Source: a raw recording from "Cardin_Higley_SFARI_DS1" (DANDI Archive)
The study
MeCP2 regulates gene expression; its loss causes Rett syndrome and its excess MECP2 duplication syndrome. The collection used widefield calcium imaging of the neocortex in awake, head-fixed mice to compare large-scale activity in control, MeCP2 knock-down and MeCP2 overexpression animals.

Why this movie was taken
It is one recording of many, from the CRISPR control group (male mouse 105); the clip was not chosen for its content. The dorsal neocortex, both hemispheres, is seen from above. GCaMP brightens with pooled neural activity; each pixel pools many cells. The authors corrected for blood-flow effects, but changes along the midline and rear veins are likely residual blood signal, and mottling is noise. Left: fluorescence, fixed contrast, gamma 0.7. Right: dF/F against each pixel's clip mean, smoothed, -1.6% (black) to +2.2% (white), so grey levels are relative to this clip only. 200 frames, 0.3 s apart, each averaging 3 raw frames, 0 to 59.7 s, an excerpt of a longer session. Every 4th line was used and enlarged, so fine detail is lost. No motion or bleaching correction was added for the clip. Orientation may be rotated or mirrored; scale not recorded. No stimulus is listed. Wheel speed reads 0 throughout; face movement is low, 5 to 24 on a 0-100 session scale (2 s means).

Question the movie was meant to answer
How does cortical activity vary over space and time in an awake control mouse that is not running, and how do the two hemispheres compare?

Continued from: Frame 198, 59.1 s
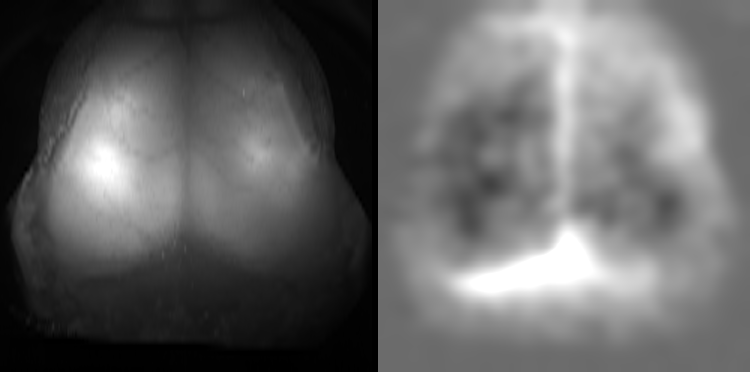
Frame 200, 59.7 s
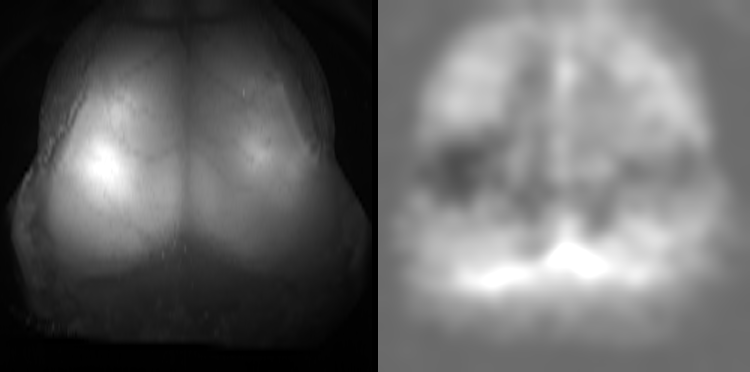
The cortex ends the clip with frontal and posterior areas recovering on both sides while parts of the lateral and central cortex between them, probably somatosensory, lag. At 59.4 s the stronger low lies in the dimmer hemisphere. By 59.7 s that low has weakened to a faint band, and a compact low has appeared farther laterally in the brighter hemisphere, probably in face or whisker cortex. Anterolateral and posterolateral activity meanwhile rises on both sides. This echoes 16.2 and 23.7 s, though less symmetrically: a shared drive probably lifts most areas, while separate thalamic input or local inhibition sets the lateral ones.

The dimmer side's lateral rise at 59.1 s has mostly faded by 59.4 s while the rear edge stays at the display ceiling, so brief firing or slight movement explains it better than the slow venous signal. The midline streak weakens too, but the rear edge remains probably vascular and may inflate the neighbouring posterior rise.

Across this control minute without running, the hemispheres often paired, but their strength and timing differed.

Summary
The dorsal neocortex couples its areas through corticocortical, callosal and subcortical connections. GCaMP reports their pooled activity, not single-cell firing. In this awake, non-running mouse, cortical activity rose and fell so fast that a typical site's signal was nearly unrelated to itself after 0.6 s, and it repeatedly changed territory. Anterolateral frontal cortex, probably motor or orofacial, was strongly active on both sides at 11.7, 14.4, 21.3, 23.4 and 48.0 s. Paired frontal lows followed some of these events (12.6–13.2, 24.3, 57.6 s) but not others (14.4, 48.0 s). Posterior cortex rose on both sides at 2.4, 5.1, 14.1 and 20.4 s. Lateral areas, probably somatosensory, were active in pairs (20.4, 35.7, 44.4 s) or on one side (28.5, 34.2, 41.4 s). Near-global rises came at 6.9, 14.4, 16.2, 23.7, 53.7 and 57.0 s, and near-global lows at 5.7–6.0, 12.6–13.2, 22.8 and 57.9 s. Shared thalamic or neuromodulatory drive, shaped by local circuits, probably explains this mixture. The rear midline signal changed far more slowly, remaining strongly related to itself after 3 s, and the same pattern over the large veins recurs in another recording of this mouse, so it is probably largely vascular.

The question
The movie answers this for one minute. Activity varied greatly without running, switching among frontal, lateral, posterior and near-global patterns. Its size followed the 2 s face-movement averages only weakly, though brief movements could be hidden. Matching areas of the two hemispheres were strongly but unequally correlated: about 0.9 for medial and posterior cortex, 0.8 for frontal and 0.5 for lateral. In other mice too, pairing tends to weaken with distance from the midline (PMC6510533). The sides differed most at 21.9 s, when the brighter hemisphere was active almost alone, and a weaker event favoured the dimmer one at 28.5–28.8 s. Neither hemisphere led everywhere: the dimmer side tended to be slightly ahead in lateral cortex and the brighter side in posterior cortex, but 0.3 s sampling limits this.

One minute from one control animal, measured against its own clip mean, cannot show what is typical or how MeCP2 changes it. Area names are inferred, and residual blood signal limits the rear and midline (53.1, 59.7 s).

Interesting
1. Lateral areas barely joined two broad rises (16.2, 23.7 s), yet were active while much other cortex was low (27.0, 35.7 s). At 20.4 and 57.0 s they joined strongly, so the sparing is not fixed. They may have separate thalamic drive or strong local inhibition. I am fairly sure of the pattern, but unsure of the mechanism. Atlas registration, whisker video and thalamic silencing would test it.

2. Frontal lows followed some frontal bursts, but several deep lows had no burst in the preceding second, including 39.3 s, which came before a rise at 40.2 s. Adaptation could explain the first kind but not the second; inhibition or withdrawn drive could contribute. I am sure of the swings, and unsure of their cause. More sessions, with electrophysiology and blood-absorption signals, could separate these.

3. The one-sided event at 21.9 s was followed by broad activity on both sides at 22.2 s, but the mirror site of its focus rose only modestly, and a lopsided trough came at 22.8 s. This could be callosal or polysynaptic recruitment, or a later shared drive. I am confident of the order, and that brain movement was too small to explain it, but have low confidence in the route. Faster imaging, recording from both sides and callosal silencing would test it.

